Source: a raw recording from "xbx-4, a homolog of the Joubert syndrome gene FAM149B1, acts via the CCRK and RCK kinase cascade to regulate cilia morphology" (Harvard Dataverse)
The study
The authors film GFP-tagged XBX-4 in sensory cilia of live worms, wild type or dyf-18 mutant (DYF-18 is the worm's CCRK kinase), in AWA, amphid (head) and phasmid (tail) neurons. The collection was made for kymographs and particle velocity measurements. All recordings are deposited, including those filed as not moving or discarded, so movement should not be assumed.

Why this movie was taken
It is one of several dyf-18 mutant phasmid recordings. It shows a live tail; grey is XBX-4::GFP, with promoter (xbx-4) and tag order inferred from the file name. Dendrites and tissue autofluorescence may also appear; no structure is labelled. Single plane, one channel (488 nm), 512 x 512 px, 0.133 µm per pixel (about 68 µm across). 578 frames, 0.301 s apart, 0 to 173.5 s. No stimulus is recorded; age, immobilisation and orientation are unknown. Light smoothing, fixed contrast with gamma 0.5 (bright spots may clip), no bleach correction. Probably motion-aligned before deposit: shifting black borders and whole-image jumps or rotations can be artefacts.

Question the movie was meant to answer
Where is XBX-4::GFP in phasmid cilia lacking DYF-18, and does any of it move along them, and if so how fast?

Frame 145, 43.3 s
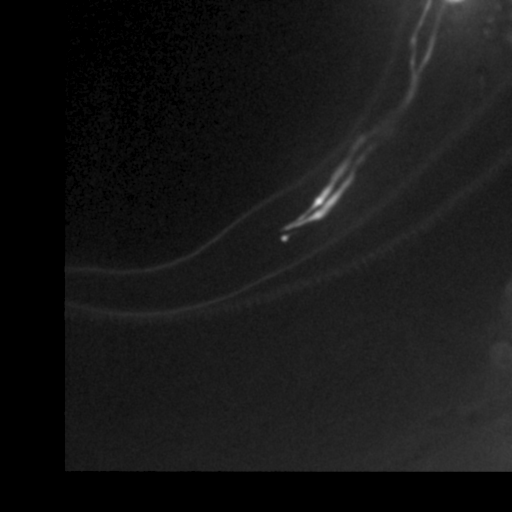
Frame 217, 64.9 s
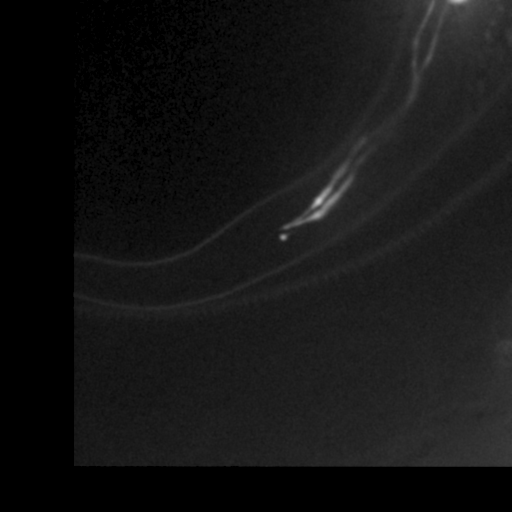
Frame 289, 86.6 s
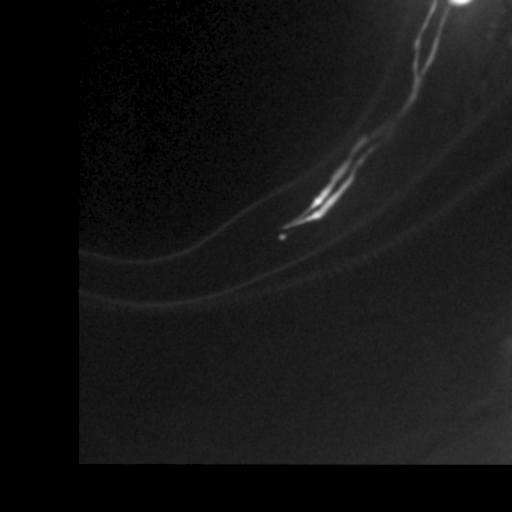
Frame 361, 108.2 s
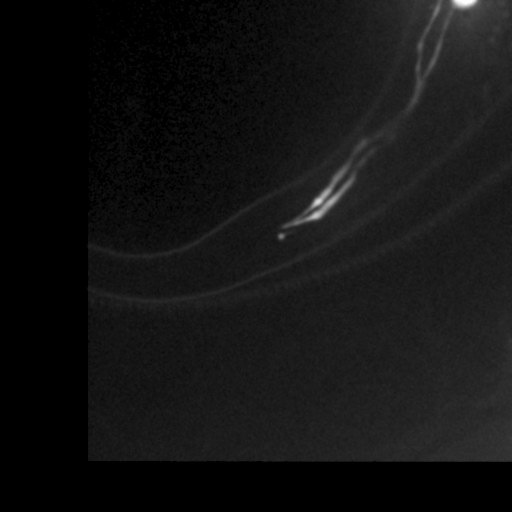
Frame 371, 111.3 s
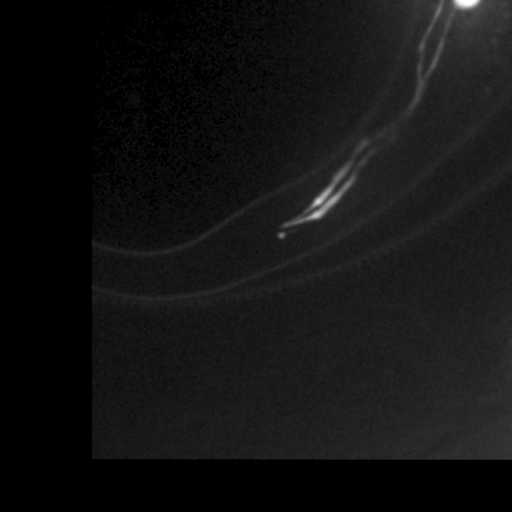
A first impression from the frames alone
XBX-4 travels outward without DYF-18, but at only about 0.1-0.3 µm/s. Seen in the close viewing recorded in the notes: faint XBX-4 patches leave the pool edges and advance tipward, most clearly at about 36-50, 93-113, 139-150 and 162-173 s. The last two runs occur while the tissue creeps at only about 0.025 µm/s or less, so worm sliding cannot carry them. Established: worm IFT usually runs at about 0.5-1 µm/s. The notes put two wild-type recordings of this collection at 0.6-1 µm/s and three other dyf-18 recordings at 0.2-0.4 µm/s. Inference: losing the kinase slows the carrier, changes which motor is engaged, or leaves XBX-4 on a slow subset or in repeated bind-and-release. The sample is small.

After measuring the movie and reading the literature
Cilium protein crawls outward without kinase DYF-18
In one worm lacking the kinase DYF-18, patches of the tagged cilium protein XBX-4 creep toward the tips of both tail cilia at roughly 0.1-0.3 µm/s; one of three other mutant recordings clearly repeats this, and two of two normal recordings show mainly faster motion, about 0.8-1.2 µm/s.

Each phasmid cilium here is a thin process running outward from a bright pool of XBX-4::GFP. The first reader saw faint patches leaving the pools and creeping tipward. They are there, in 2 of 2 processes. After aligning the thin ends to themselves, kymographs show repeated tipward slanted tracks, including in all four named windows. Speed peaks at 0.10 µm/s in the lower process and 0.22 in the upper, with no baseward excess; track medians are 0.23 and 0.25 µm/s. The track scanner also gave 5 baseward hits per process against 13 and 14 tipward, so some hits are noise.

Could handling of the images have made this? In the windows the tip moves relative to the pool by at most 0.006 µm/s along the axis. No frames are exact repeats. Focus jumps make horizontal bands. The 0.3-s frames are short enough for 1 µm/s motion, and wild-type films handled the same way do show it. It is a single plane, the paths were hand-placed then snapped to the ridge, and the two processes converge near the tip, so their signals may mix. None of these gives one-way slow tracks.

Across movies the evidence is narrower than the first reader said. Of three other dyf-18 movies, one is clear (152, 0.25-0.28 µm/s), one weak (150, whose track scan shows no tipward bias) and one inconclusive (192). Two of two wild types peak at 0.8-1.2 µm/s. The contrast is in the dominant speed: wild-type 209 also has a slow tipward component, and two spectra of this movie carry a small shoulder at 0.8 µm/s. Injected normal-speed tracks of 10% amplitude were recovered in the mutants; 5% ones barely, so a minor fast population is not excluded.

What is untested is the cause. No train or motor marker was filmed, no rescue was available, and six movies cannot separate genotype from worm-to-worm differences. The likeliest reading, about 60%, is that XBX-4 rides intraflagellar transport slowed by loss of the CCRK-to-DYF-5 cascade. Slow binding and release by XBX-4 alone is the main rival; I did not test for short fast runs.

The result is largely expected. The record says the authors quantified XBX-4 velocities in both genotypes; the paper could not be opened, so agreement is inferred. The nearest paper I opened, PMC4171540, says dyf-5 loss puts the IFT complex on kinesin-II, and Burghoorn 2007's title says it slows the motors. Left as possibly new is only that the speed seems lower than kinesin-II alone should give.

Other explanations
1. XBX-4 alone is slow: bind-and-release on normal trains, or a slow subset. About 22%. For: net speed below kinesin-II. Against, weakly: tracks look continuous over 2-3.5 µm. They were smoothed over time, and no test for short fast runs was made. Needs a second marker.

2. Worm- or movie-specific slowing (temperature, anaesthetic, light damage, expression). About 15%. For: few worms, immobilisation unknown, only 1 of 3 other mutant movies is clear. Against: that one repeats it and 2 of 2 wild types are fast.

3. Focus, registration or tissue creep. About 2%. Against: axial creep at most 0.006 µm/s in the windows, and one direction only.

4. Membrane bulges or axoneme growth. About 1%. Tip-to-pool distance barely changes in the windows.

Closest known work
Nearest opened: PMC4171540. It states that in C. elegans dyf-5 mutants the IFT complex travels with kinesin-II, which enters the distal segment; its own data show ICK depletion in mouse cells raises anterograde speed. Same pathway; differs in gene, cargo and, for the mouse data, direction. Left as new relative to it: XBX-4 as the cargo, dyf-18 as the gene, and the 0.1-0.3 µm/s speed, all probably already in the source paper.

Others:
- PMC8692433, source: not readable.
- PMC1855366, Burghoorn 2007: not readable; title, cited in PMC9391949 (opened), says dyf-5 mutation reduces kinesin-2 speed.
- Yi 2018, Traffic 19:522: not opened; title, cited in PMC11412320 (opened), says MAK and CCRK regulate kinesin-2 motility in worm neuronal cilia.
- PMC12237634: opened; DYF-5 in train turnaround and tubulin unloading.

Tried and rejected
- Repeated frames: rejected.
- Sliding or elongation: rejected as the carrier.
- Abundant normal-speed tracks in the mutant: not seen at 10% amplitude; a population at or below about 5%, or a minor shoulder, is not excluded.
- Retrograde defect: no claim. Mutants lack baseward excess, but the wild-type baseward signal is broad and may include whole-cilium flicker.
- Difference between the two processes: not tested; withdrawn. The processes converge near the tip, so light spill between the two kymographs is possible and they are not fully independent.
- The slow-band tip/base ratio does not by itself separate genotypes (wild-type 209: 2.87; mutant 192: 0.80).
- Radon script failed, redone. PMC12065640, tried from memory, was an unrelated paper; PMC12020746 not in the collection.

